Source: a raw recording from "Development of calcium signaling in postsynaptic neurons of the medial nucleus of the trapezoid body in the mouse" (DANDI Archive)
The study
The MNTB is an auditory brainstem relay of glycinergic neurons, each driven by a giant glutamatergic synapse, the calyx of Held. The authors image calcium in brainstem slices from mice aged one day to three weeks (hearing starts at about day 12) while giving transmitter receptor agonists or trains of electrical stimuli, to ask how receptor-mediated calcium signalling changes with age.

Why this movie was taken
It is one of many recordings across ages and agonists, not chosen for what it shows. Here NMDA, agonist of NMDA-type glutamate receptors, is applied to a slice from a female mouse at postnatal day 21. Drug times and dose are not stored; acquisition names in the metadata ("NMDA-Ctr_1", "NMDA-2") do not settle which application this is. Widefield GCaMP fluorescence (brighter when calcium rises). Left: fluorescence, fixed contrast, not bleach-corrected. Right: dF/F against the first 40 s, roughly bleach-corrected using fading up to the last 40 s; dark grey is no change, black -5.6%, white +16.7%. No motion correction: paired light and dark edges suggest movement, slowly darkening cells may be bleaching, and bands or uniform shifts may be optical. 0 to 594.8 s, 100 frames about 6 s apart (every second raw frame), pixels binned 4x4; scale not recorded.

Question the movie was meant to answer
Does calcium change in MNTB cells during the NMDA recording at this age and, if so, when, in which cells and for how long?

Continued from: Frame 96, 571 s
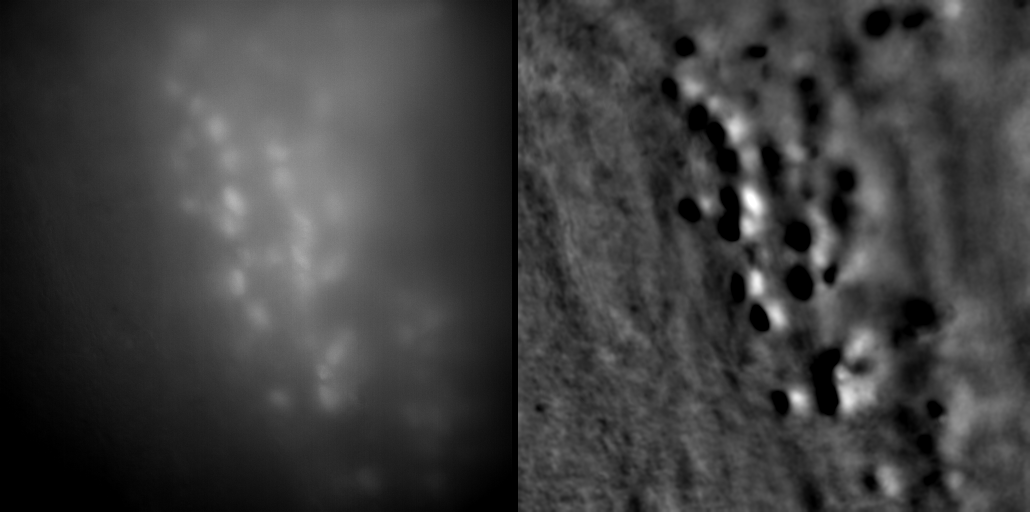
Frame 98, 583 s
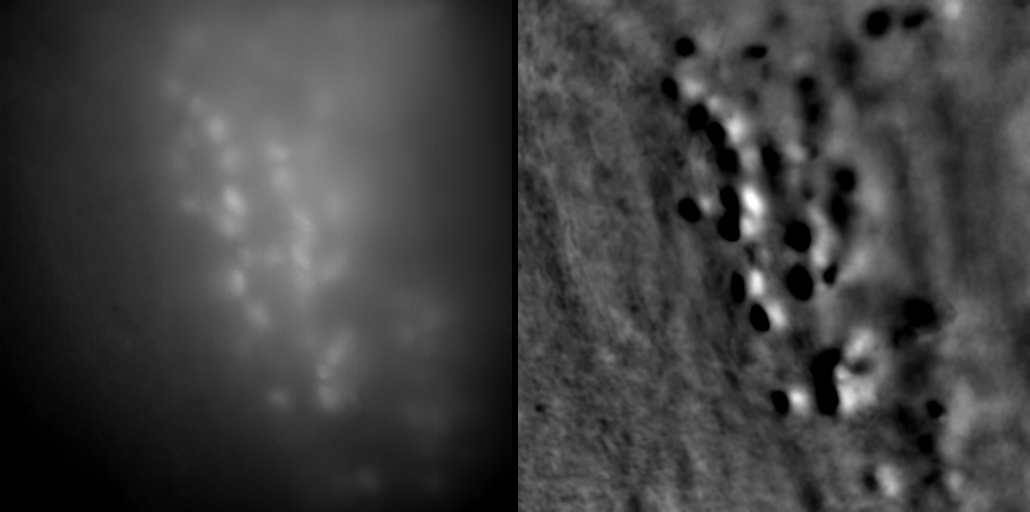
The MNTB neurons show no new calcium rise between 571 and 583 s. The outer soma beside the tapered-end group stays near its resting level through 577 and 583 s, after its small rise around 565 s. Every other soma's bright side, where the displaced cell now lies, is at nearly the same level at 583 s as before. The darkening at both ends at 577 s takes in cells, fibre-rich tissue and background and is gone six seconds later, so it is again probably optical rather than calcium leaving the cytoplasm.

These frames fall in the last 40 s, which set the fading correction, so a near-zero field-wide dF/F here is partly built in. The evidence against a large late rise is that no soma departs from its neighbours and the uncorrected fluorescence stays level.

The calcium events so far are brief and solitary: one neuron at 186 s, another at 252 s, and the small rise at 565 s, each in a different cell. Shared calcium entry through NMDA receptors may be too small to detect at this age, but without a drug time, missing exposure explains its absence equally well.

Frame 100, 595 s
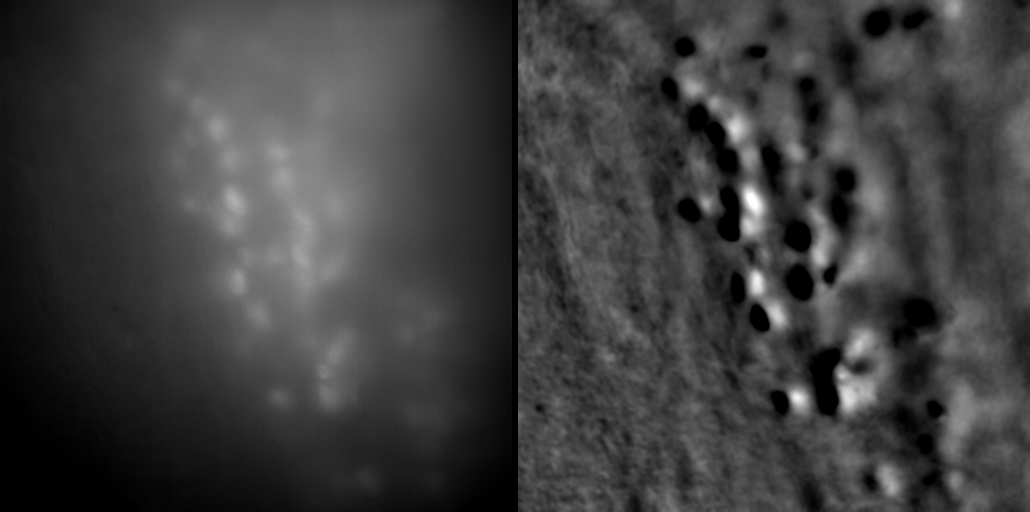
The outer neuron beside the tapered-end group takes up a little calcium again: at 589 s its soma brightens by just over 1%, and at 595 s it is still partly raised. Its neighbours, including the tapered-end group, do not follow. A second small rise in the same cell some 24 s after the last suggests intermittent firing or input to that neuron, or slow loading in a stressed one; the recording ends before its course is clear.

Over the full ten minutes no group of neurons shows a sustained calcium rise that can be separated from tissue sliding, focus change and fading. Three neurons do show brief rises, a strong one at 186 s, a smaller one at 252 s and these faint late ones, and they act at different times. That is not how cells reached together by a bath agonist usually behave, so NMDA cannot be named as the cause.

If NMDA did reach these cells, their receptors probably passed too little current, through magnesium block at rest or the developmental decline reported elsewhere, to raise somatic calcium visibly in most of them. Without a drug time, this recording cannot distinguish that from missing exposure.

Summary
Each MNTB principal neuron is normally driven by one calyx of Held. NMDA can let calcium in directly through NMDA receptors, or through voltage-gated channels if the cell depolarizes, while buffers, pumps and exchangers limit the rise.

About two dozen GCaMP-bright somata show no shared, sustained calcium rise in 595 s. Three show brief rises, each alone. A neuron in the long chain brightens by about 8% at 186 s and decays over some 30 s. One in the centre rises by about 3%, peaking at 252 s and back by 264 s. An outer one beside the tapered-end group rises by just over 1% at 565 and 589 s.

The slice slides throughout, fastest at 204 to 270 s and quickening again around 409 to 469 s, about one soma width in all. Dark patches mark where somata were and bright sides where they lie now. Most somata also blur and fade, probably through focus loss and bleaching.

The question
Calcium does change, but only briefly, in single cells at unrelated times. Large, shared entry is absent. After allowing for movement, a sudden rise of 1 to 2% in a distinct soma would have been seen; slow or smaller rises, or ones between frames, could be missed.

Recordings from the same dataset give context. In an AMPA recording from this mouse, about a quarter of the measured bright spots jump together near 180 s, so this animal's cells and sensor can respond, although it may be another slice. In NMDA recordings at days 7 and 14, many cells rise from about 150 to 240 s; in one other day-21 NMDA recording, blurrier than this one, none steps up. This fits a weak NMDA response at this age, through magnesium block at rest (PMC5541344) or fewer receptors. Since drug time and dose are not stored, missing exposure is not excluded.

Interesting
1. The 186 s neuron flares when cells in the sibling recordings begin to respond, so it could be an unusually NMDA-sensitive cell. Its solitude, and the unrelated events at 252, 565 and 589 s, fit spontaneous firing or calyx input at least as well. That the rises are real is fairly certain, least so for the faint late ones; their cause is not known. Repeats with AMPA and NMDA receptor blockers, paired with recording, would test it.

2. Somata fade unequally. In the brightest pair, the lower cell loses most of its prominence between 270 and 547 s while the upper keeps about three quarters, and two large central somata smear together by 348 s. Depth change is the likeliest cause, because the fading cells also broaden, but loss of GCaMP from damaged cells is possible. Refocusing and a membrane-integrity dye would separate these.

3. The tapered-end group seems to brighten in dF/F, but its somata, followed as they move, broaden and end dimmer. The apparent gain is probably displaced, blurred cells lighting formerly darker tissue rather than calcium loading. Confidence is moderate. Volumetric imaging with a calcium-insensitive red marker would test it.

